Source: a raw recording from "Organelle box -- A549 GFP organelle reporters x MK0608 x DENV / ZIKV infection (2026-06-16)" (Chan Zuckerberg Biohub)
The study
Live A549 human lung adenocarcinoma cells carrying a GFP organelle marker and an mCherry virus reporter are filmed with or without dengue or Zika virus, and with MK-0608 (an inhibitor of viral genome replication) or its solvent DMSO.

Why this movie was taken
It is one of 16 fields of the Zika plus DMSO condition, in a collection comparing infection and drug arms; it was not chosen for what it shows. Top left: GFP-TOMM20 (mitochondrial outer membrane), maximum projection that may miss part of the cell depth. Top right: label-free phase, one plane. Bottom left: mCherry pAL17, a ZIKV translocation sensor; from general knowledge, such sensors are ER-anchored and built to enter the nucleus if cut by viral protease. Bottom right: merge, GFP green, mCherry magenta. Four frames, at 0, 6, 12 and 18 h after the first; filming began a few hours after virus was added (exact delay and dose not given). 0.353 µm per pixel. Spinning-disk confocal; gamma 0.7, fixed contrast, bright parts can saturate; no bleaching, drift or focus correction. Cells may move, divide or detach unseen between frames.

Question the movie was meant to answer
Over 18 h in Zika-exposed, vehicle-treated cells, do the sensor's location, the mitochondria or the cells change, and if so when and in which cells?

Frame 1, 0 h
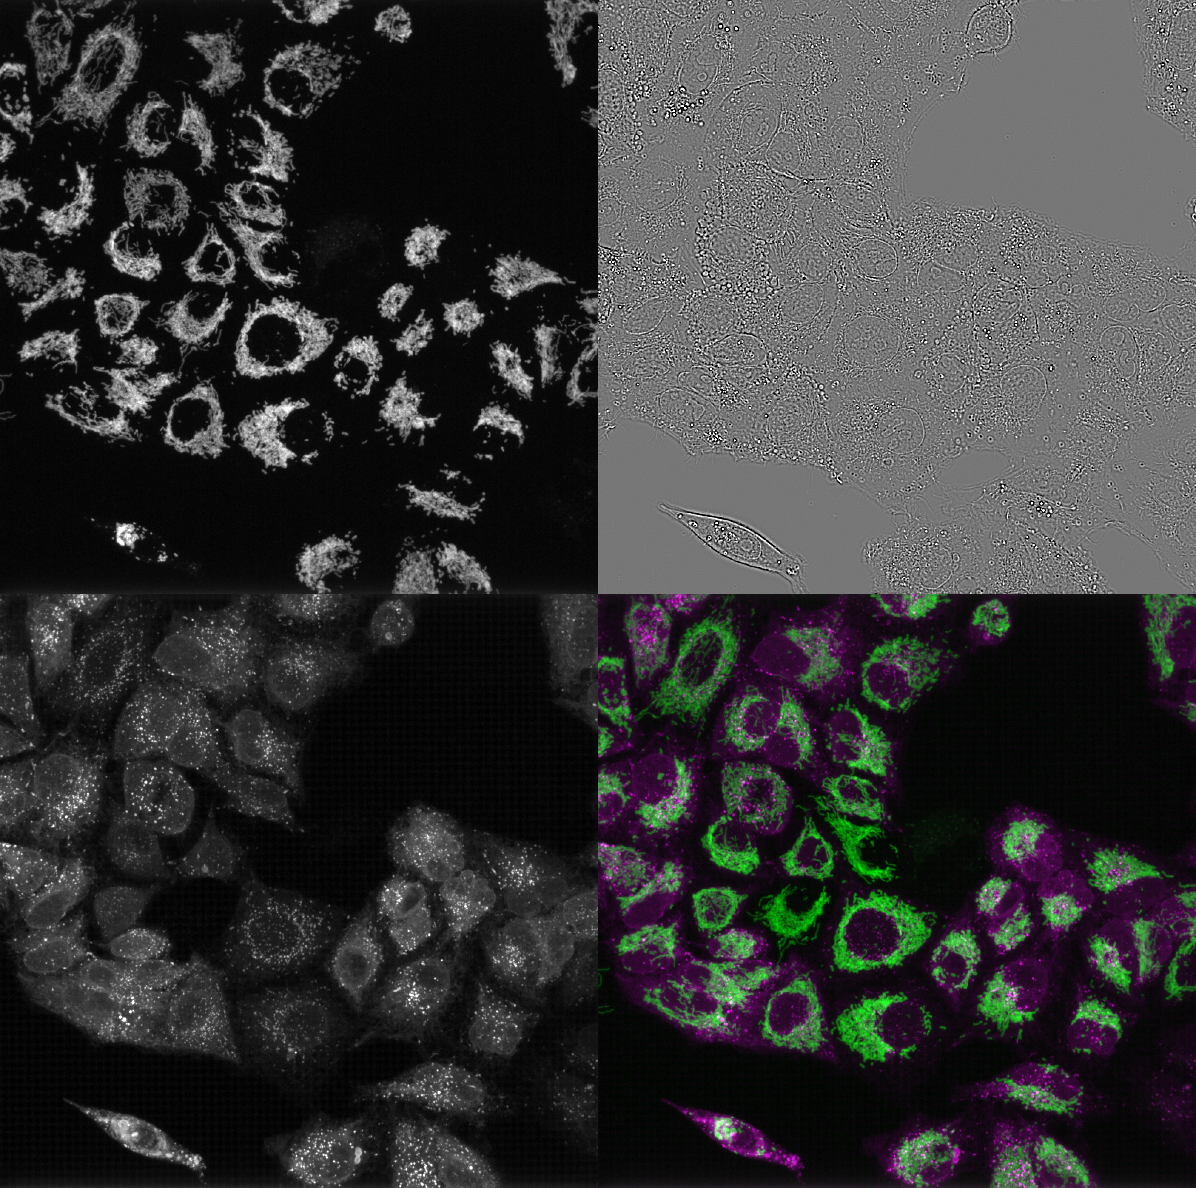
These A549 cells are lung epithelial cells in which Zika virus, once inside, has its RNA translated at the ER into one polyprotein. The viral NS2B-NS3 protease helps cut this up, and the genome is then copied in ER-derived compartments. The sensor exploits that step: uncut, it should stay on the ER, and cleavage should free mCherry to enter the nucleus. TOMM20 marks the mitochondria, which supply energy and also host MAVS, the adaptor for sensing viral RNA. DMSO leaves replication unblocked, so the movie asks which cells become productively infected and what follows.

At this first time point most cells look healthy, spread in a flat, incomplete sheet. Their mitochondria form threads and short rods, gathered in rings or crescents around the nuclei. The sensor lies in a cytoplasmic pool with many puncta, possibly mCherry accumulating in lysosomes, and it outlines many nuclei with a thin rim, as an uncut ER protein should because the nuclear envelope is continuous with the ER. Its level varies, and some cells with strong TOMM20 have almost none and could not report infection. Some nuclei nearly match their cytoplasm, but none stands out as clearly sensor-filled, so there is no convincing protease activity yet; unreplicated virus would be invisible. A few rimmed nuclei below the gap are already lobed, so irregular nuclear shape precedes any sensor response. One isolated spindle-shaped cell differs, with clumped mitochondria and strong sensor signal. It is probably stressed or poorly attached, and infection cannot be assumed.

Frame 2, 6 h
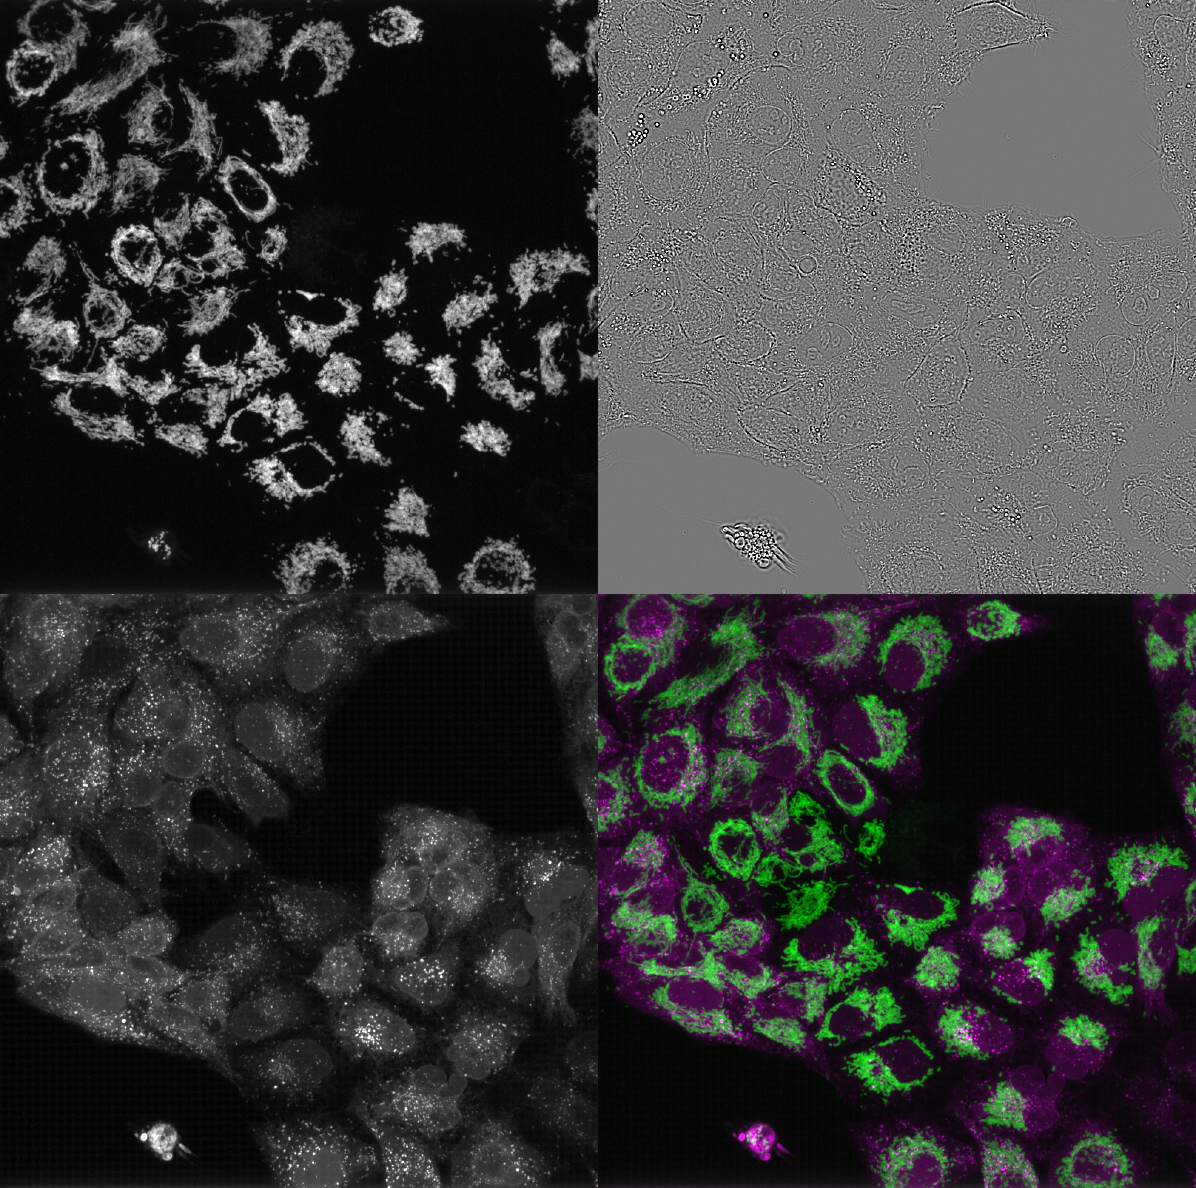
Protease cleavage has probably begun in a handful of cells, while most of the sheet shows no switch to a productively infected state. Most nuclei still carry the thin sensor rim of an uncut ER protein. A two-lobed nucleus and a round one in the right-hand part of the sheet, an oval one in the lower-left cluster and one at the gap's upper-left edge now look instead like smooth, evenly filled discs, roughly 1.2 to 1.9 times their cytoplasm, with the rim faint or lost. The contrast is weak, and an occasional nucleus in uninfected cells looks similar, so no single cell is proven infected.

The cells are alive and motile. They have packed more closely, the gap has shrunk by nearly a fifth, and the rounded cell at its top edge has spread and extended a pointed protrusion.

Mitochondria remain perinuclear. In several central and right-hand cells they look shorter and thicker, perhaps reflecting fission or swelling under infection, imaging or crowding stress, while neighbours keep long threads.

The isolated spindle cell has collapsed into a small, blebbed body trailing retraction fibres, its TOMM20 reduced to dots. It is probably dying, and its earlier clumped mitochondria suggest it was already failing, so Zika need not be the cause.

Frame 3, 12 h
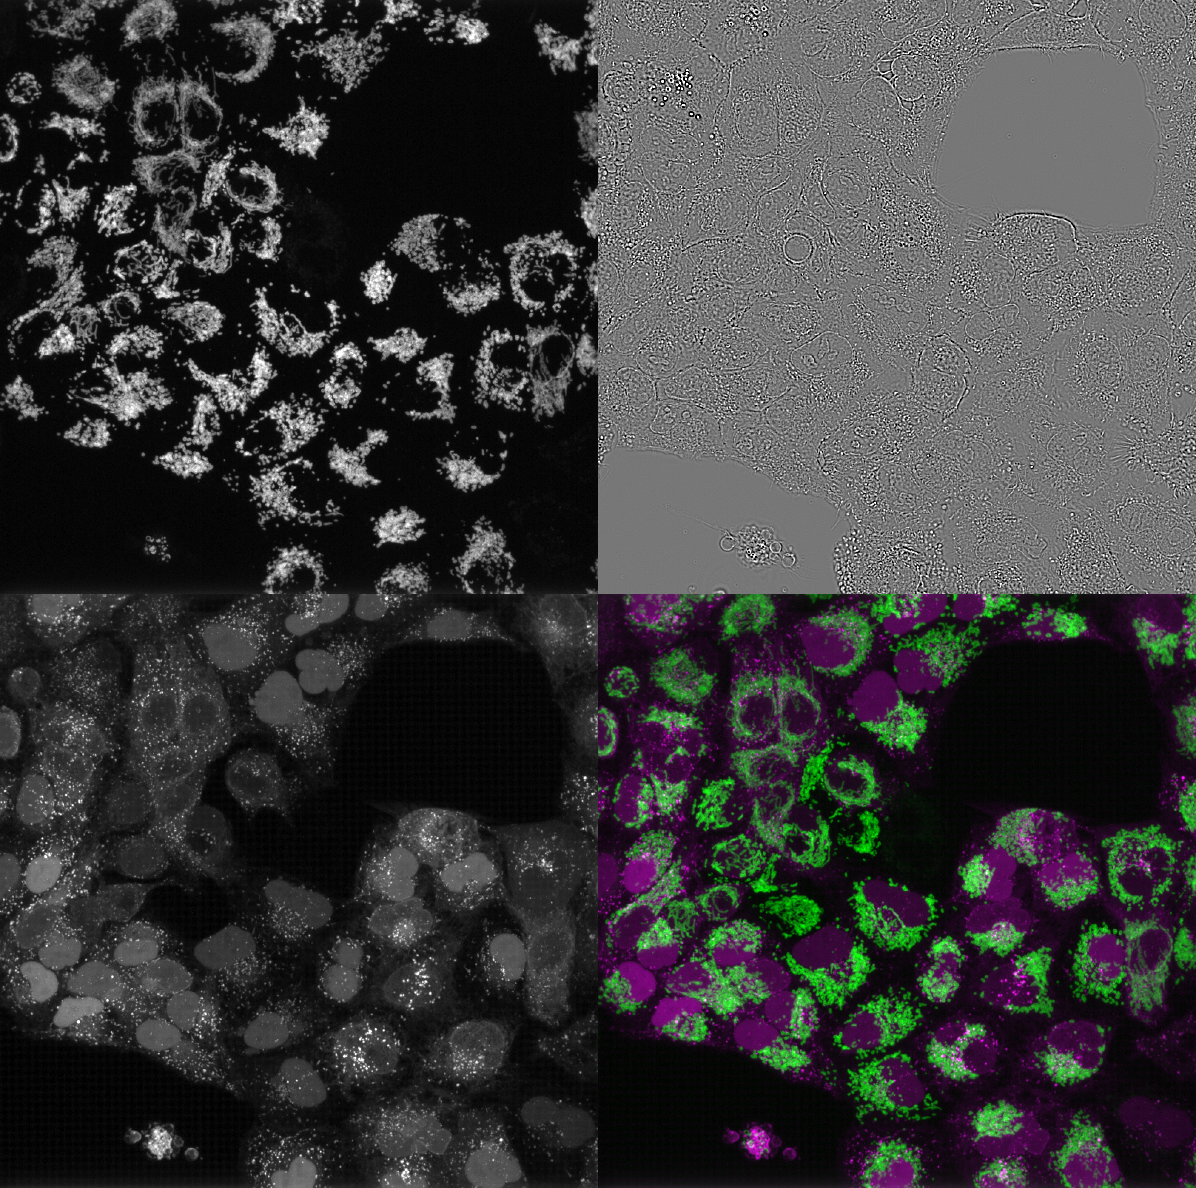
Zika replication has probably become productive in much of the sheet between 6 and 12 h, because viral protease now appears to be cutting the sensor in many cells. Their nuclei have filled with mCherry, lost the envelope rim and stand out above a dimmer cytoplasm, commonly two- to five-fold, most strongly in the lower-left cluster, but also along the top, centre and right. That contrast argues for translocation over cell thickness, and uninfected fields filmed the same way show almost no such nuclei. In a related ER-anchored reporter, dengue-driven translocation began about 8 h after infection (PMC9640912), so the timing is plausible. Several filled nuclei are already two-lobed or notched.

Mitochondria in many sensor-positive cells have shortened into rods and dots, often heaped on one side of the nucleus, although crescents were common at 0 h. A group of upper-left cells with dark nuclei keep fine threads under the same illumination, as does a dark-nucleus cell at the right, so fragmentation seems to track infection more than imaging stress. Increased fission or reduced fusion could cause it, and ER remodelling might displace the mitochondria, but neither is visible here.

Infected cells remain attached, and cells have spread across the gap's upper margin. Only the isolated cell has deteriorated further, into a cluster of blebs.

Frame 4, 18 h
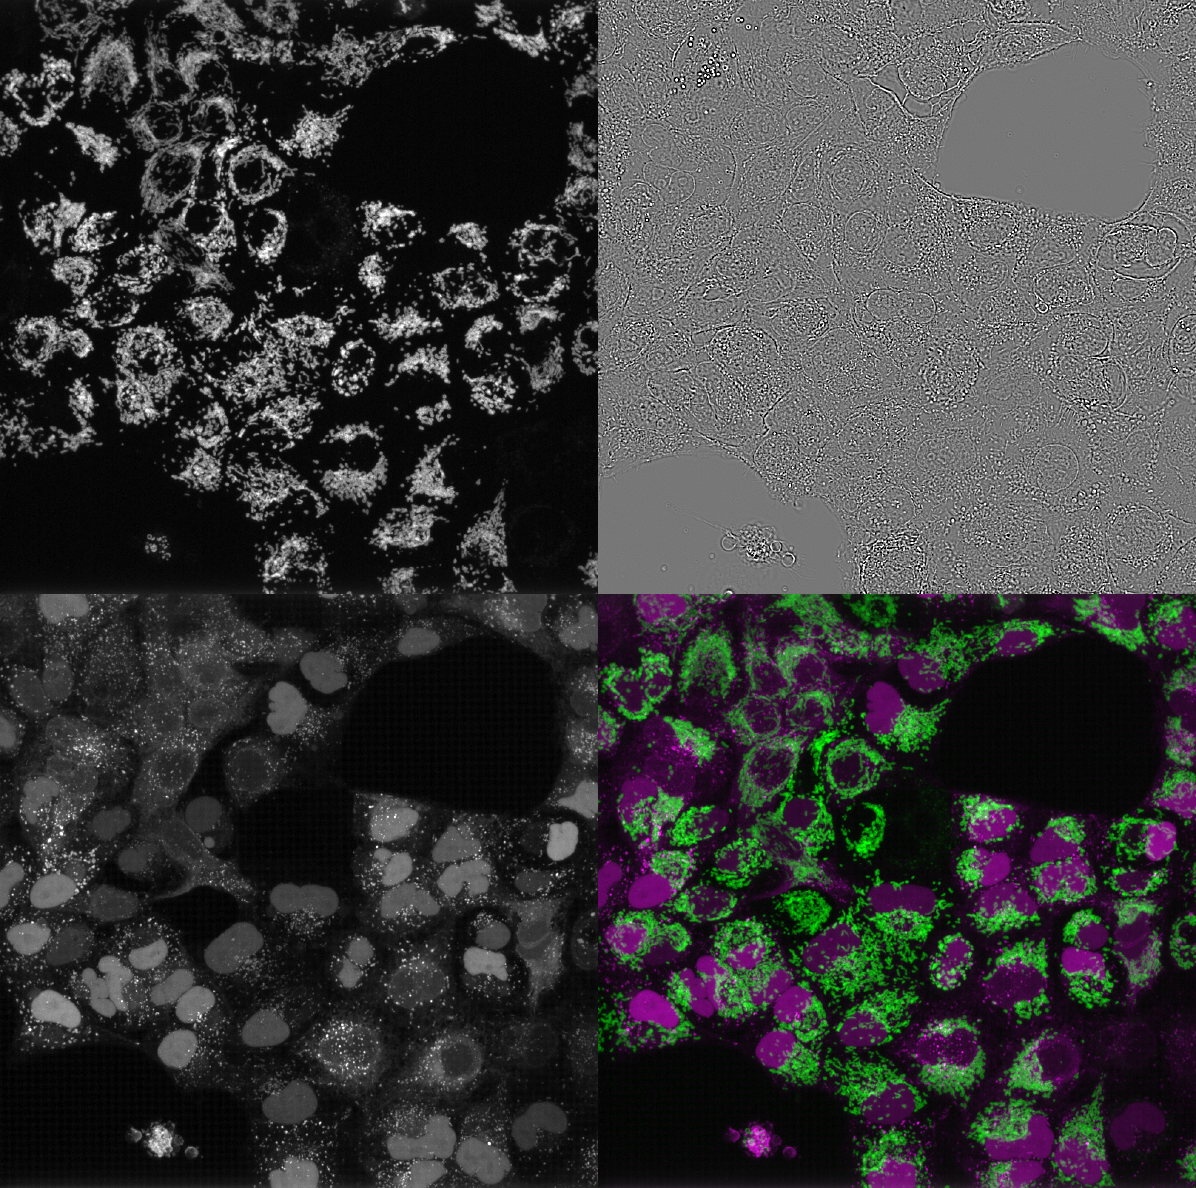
Zika protease activity has probably continued and strengthened in the infected part of the sheet. More cells, notably below the gap and in the lower-left cluster, now have bright, sharply bounded mCherry nuclei, and their diffuse cytoplasmic signal has fallen, so the contrast reaches four- to eight-fold in many. The upper-left group, a cell near the right margin and a few cells lower down keep nuclei darker than their cytoplasm, so they may be uninfected, infected later or poor reporters.

Many sensor-filled nuclei are kidney-shaped or lobed, as several were at 12 h. In other Zika-infected cells the perinuclear replication compartment distorts the nucleus into a concave bean shape, increasingly between 12 and 24 h (PMC8699624). That may apply here, but lobed nuclei were present before the sensor responded and occur in uninfected cells, and a filled nucleus simply shows its outline better.

Mitochondria in most sensor-positive cells remain short rods or dots, but several central cells now spread them widely, so one-sided heaping is not a fixed endpoint. Fine threads persist mainly in the dark-nucleus cells. Most infected cells stay attached without widespread lysis. One cell at the right end of the gap's lower margin, with among the brightest nuclei, now lies inside a sharp, rounded outline and may be rounding up or being enclosed by a neighbour. The isolated corpse is almost unchanged.

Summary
Zika virus translates its RNA into one polyprotein at the ER, and the viral NS2B-NS3 protease helps cut it. The same protease should cut the ER-anchored sensor, so mCherry in the nucleus reports viral protease rather than virus entry. At 0 h these A549 cells kept the sensor in the cytoplasm, in puncta and in a thin rim around many nuclei, and most held mitochondria as threads and short rods. At 6 h a handful of nuclei had become smooth discs slightly brighter than their cytoplasm with a faint or lost rim, probably early cleavage. By 12 h many nuclei had clearly filled with mCherry, and by 18 h more were bright above weak cytoplasm, as expected if protease kept working. Mitochondria in most of these cells shortened into rods and dots, while several dark-nucleus cells kept fine threads. The sheet stayed attached and motile, and its main gap shrank by about 40%. Only an isolated spindle-shaped cell, abnormal from the start, visibly collapsed, between 0 and 6 h; one bright-nucleus cell lay inside a rounded outline by 18 h.

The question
Largely answered for this field. The sensor's location does change: weakly in a few cells at 6 h, clearly at 12 h, more strongly at 18 h, in the lower-left cluster, centre, right and parts of the top. An upper-left group and scattered others keep dark nuclei. Mitochondria fragment over the same period, possibly from 6 h, mostly in sensor-positive cells. Cells rearrange without widespread death. In one uninfected DMSO field (its 6 h frame blank) and one uninfected MK-0608 field, clearly filled nuclei were rare and mitochondria mostly stayed networked, which ties both changes to virus exposure. Two fields of a Zika plus MK-0608 well showed few or weak filled nuclei at 12 h but more at 18 h, so the drug appears to delay sensor cleavage rather than abolish it; more wells are needed. Fragmentation in Zika-infected cells is known from retinal epithelium (PMC7381349). Six-hour gaps prevent firm tracking of single cells or ordering of cleavage and fragmentation, and dark nuclei do not prove absence of infection.

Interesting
1. Many sensor-filled nuclei are kidney-shaped or lobed at 12 and 18 h. A replication compartment can bend the nucleus in this way (PMC8699624), but some nuclei were lobed at 0 h, uninfected cells show lobes too, and filling makes outlines easier to see. Confidence is moderate for the shape, low for an increase and low for the cause. Test with a nuclear label that does not depend on the sensor plus ER, tubulin and dsRNA labels, scoring nuclei in all arms.

2. Dark-nucleus cells with threaded mitochondria persist as a group beside positive cells. They could be a protected or late-infected patch, perhaps through interferon, or related cells that express the sensor poorly. Confidence is moderate for the grouping and low for the cause. Test with viral antigen staining, an interferon-response reporter and JAK inhibition.

3. Cytoplasmic puncta persist in many cells whose nuclei fill while the diffuse cytoplasmic signal weakens, and uninfected cells carry them too. This pool may be lysosomal mCherry that the protease cannot release. Confidence is moderate for persistence and low for identity. Test with a lysosomal marker and a cleavage-resistant sensor.

